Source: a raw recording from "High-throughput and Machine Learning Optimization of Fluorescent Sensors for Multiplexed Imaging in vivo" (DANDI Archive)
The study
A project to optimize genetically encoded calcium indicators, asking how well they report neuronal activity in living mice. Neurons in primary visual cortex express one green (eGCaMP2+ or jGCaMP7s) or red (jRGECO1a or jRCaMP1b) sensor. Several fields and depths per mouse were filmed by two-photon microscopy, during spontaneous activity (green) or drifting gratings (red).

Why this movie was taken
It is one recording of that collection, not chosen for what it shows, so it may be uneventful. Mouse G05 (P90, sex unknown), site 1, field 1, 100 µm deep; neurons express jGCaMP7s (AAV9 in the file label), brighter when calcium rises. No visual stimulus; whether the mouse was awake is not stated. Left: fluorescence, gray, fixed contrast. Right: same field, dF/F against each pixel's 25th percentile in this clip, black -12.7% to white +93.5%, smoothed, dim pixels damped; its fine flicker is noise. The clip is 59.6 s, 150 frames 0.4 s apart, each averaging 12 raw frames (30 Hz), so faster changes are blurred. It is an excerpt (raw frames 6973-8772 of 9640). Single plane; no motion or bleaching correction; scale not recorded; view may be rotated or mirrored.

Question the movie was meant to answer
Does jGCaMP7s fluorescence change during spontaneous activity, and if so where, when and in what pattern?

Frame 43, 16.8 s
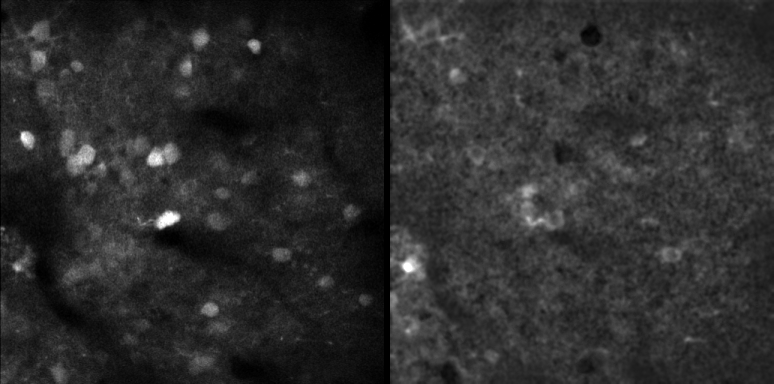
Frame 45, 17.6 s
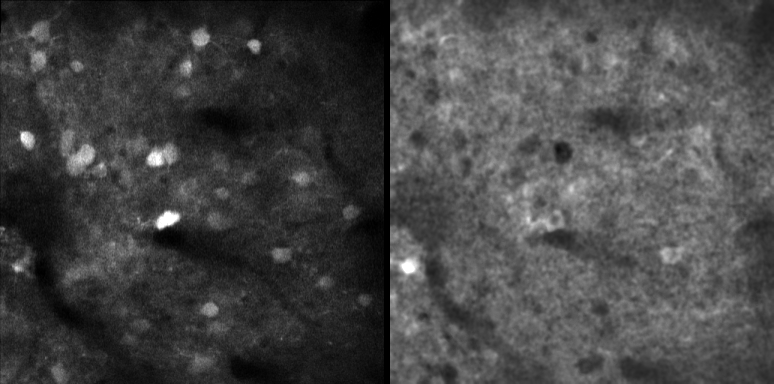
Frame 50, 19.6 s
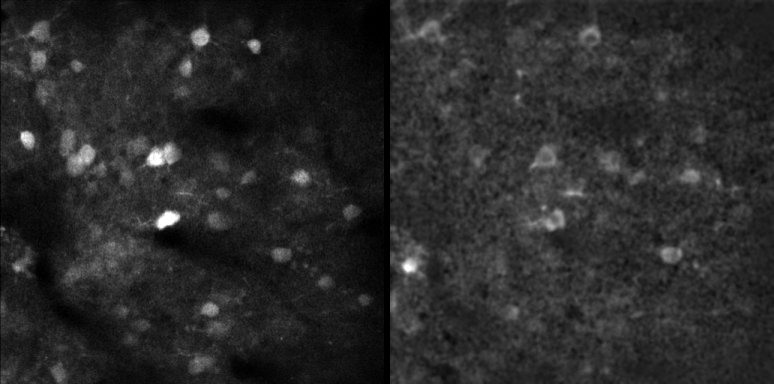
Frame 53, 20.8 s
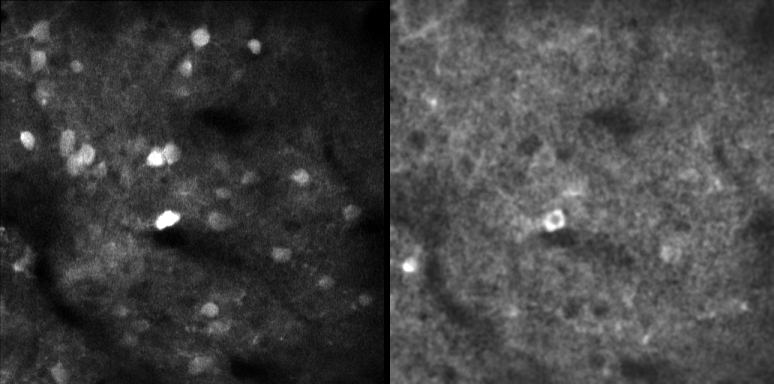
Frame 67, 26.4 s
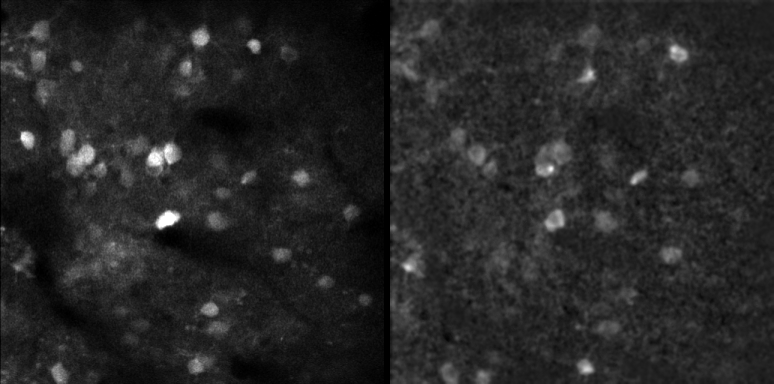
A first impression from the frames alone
A single neurite switches on twice, about 40 s apart, once with and once against the adjacent soma. Seen: the process brightens around 16-19 s as the soma's cytoplasmic ring rises. It shows a faint precursor from about 48 to 52.4 s, when network calcium is low, then flares by 56.4-57.6 s as the haze falls. During this second episode the soma is a dark gap or shows no burst. Inference: it is either another cell's neurite passing the soma or a dendritic segment with local calcium entry that does not reach the soma. The slow build-up before the flare, outside the shared volleys, suggests its own drive. A glial process or a small focus change is not excluded.

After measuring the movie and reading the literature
Thin process flares out of step with soma
A short, bent thread of a cell lit up three times in one minute, each time without a matching jump in the bright cell body it appears to touch; it may simply belong to another neuron whose body is out of view, but ownership was not tested.

What could not be tested comes first. Whether the process belongs to the bright cell body needs a z-stack or filled cell, and finer timing needs the full-rate recording; neither was available. This is one process in one minute of one movie.

Neurons in superficial visual cortex lie among thin branches of other neurons. Here a bent process, about 20 pixels long, meets a very bright cell body beside a vessel. The first reader saw it light up twice, once with and once against that cell.

The process does light up, three times. From a resting 8 gray levels above its surroundings it reaches 51 at 16-17 s, 42 at 51 s and 90 at about 57 s. The second event halves before the third begins, so it is not a steady build-up. The third arrives in one 0.4 s frame, 21 times the usual frame-to-frame noise, along the visible length. Decays take about 4-7 s. Movement and focus changes are too small to explain this. Frame averaging hides shorter delays, display clipping hides the cell's centre, and excerpting limits the count to three events; none of them creates the flares.

I followed the cell's unsaturated far edge. At 3 of 3 onsets it did not step up. Of 8 clear rises of the cell edge, 6 were not followed by a process onset within 1.6 s. Two were, and the cell had some rise in the 1.6 s before every onset; a shift test gives P = 0.087, so a delayed link is not excluded. Small process bumps also follow two further rises. The cell edge itself partly reflects shared haze (r 0.75), which weakens the test, and a slow elevation of the cell overlaps the first event.

My leading inference, about 65%, is a neurite of another neuron whose body is out of plane. Four other isolated process sites measured in this field behave alike, stepping up and fading over seconds, and another movie of this mouse has one; in the second mouse, all six candidates inspected were cell bodies. Against it, in the third event the signal reaches the cell's border, and no parent was found in the plane. A branch of the bright cell is about 18%; axon or glia are less likely and untested.

The record describes no such event, and no source paper was found. The nearest paper opened, PMC6974354, shows branches of different V1 neurons in one plane being uncorrelated and branch-only events being rare in layer 5. What is left as new is one further example of unknown owner. It is ordinary, and a reminder that touching a cell in one plane does not prove belonging to it.

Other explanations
(1) Dendrite of the bright soma with local calcium entry, about 18% (raised after). For: visible contact, E3 signal reaching the soma border, possible 1-1.6 s delay after soma rises (P 0.087), slow soma elevation during E1. Against: no soma step at 0 of 3 onsets... that is, 3 of 3 onsets lack one; 6 of 8 soma rises give no onset. But the soma rises are partly shared haze (ring-haze difference r 0.75), so some of those 8 may not be firing by this cell. Dendrite-only events were rare in V1 layer 5 (PMC6974354); layer 2/3 branches silent to back-propagating spikes are known in slices (PMC8979587).
(2) Axon segment of either cell, about 6%: not separable without scale or z.
(3) Glial or perivascular process, about 9%: it lies beside a vessel and the promoter is not recorded. Rise along the whole length within 0.4 s fits a neuron better; not tested.
(4) Focus or motion artefact, under 2%.
(5) Scatter from the soma, under 1%: the soma edge falls at onset.

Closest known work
NEAREST, opened: PMC6974354. Same: V1, whether processes and soma rise together; its Fig. 1 caption gives tuft branches of two neurons in one plane as uncorrelated (mean r 0.13) and sibling branches as r about 0.96. Differs: reconstructed layer 5 cells with known owners; nearly all tuft events were also in the soma, 3% were branch-specific. Left as new here: only one more example, with jGCaMP7s, of unknown owner.
PMC8979587 (opened): layer 2/3 branches where back-propagating spikes evoke no calcium; slice, evoked, known owner.
PMC6664352 (opened): review warning that apparent branch-specific signals may be unobserved wider events.
PMC10192216 (opened): V1 recordings with segmented apical dendrites imaged in planes apart from somata.
PMC5686812 (opened): long layer 2/3 dendrite transients in motor cortex, different question.
PMC7402678, PMC10709653 (abstracts only): process calcium in microglia and oligodendrocyte precursors, for the glial rival.

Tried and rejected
Not possible here: 30 Hz traces, the 80% of the recording outside the excerpt, z-stack. First process detector missed this process, its positive control, and was discarded; the looser one did not isolate it either and called somata processes, so its counts are unused. Checks failed; checks ended before or during the trace step; the traces are from a check. Soma core trace rejected (clipped). 'Slow build-up before the flare' rejected: E2 falls by half first. 'Once with the soma' weakened: E1 starts while the soma edge falls, though 0.8 s after a soma rise. My earlier statement that the signal stops before the soma edge in every event is withdrawn: E3 reaches the border.
A check also found two other process sites in this field (y207 x280; y347 x71) correlated 0.93, stepping at f128 and f126; it does not bear on this soma and was not pursued.

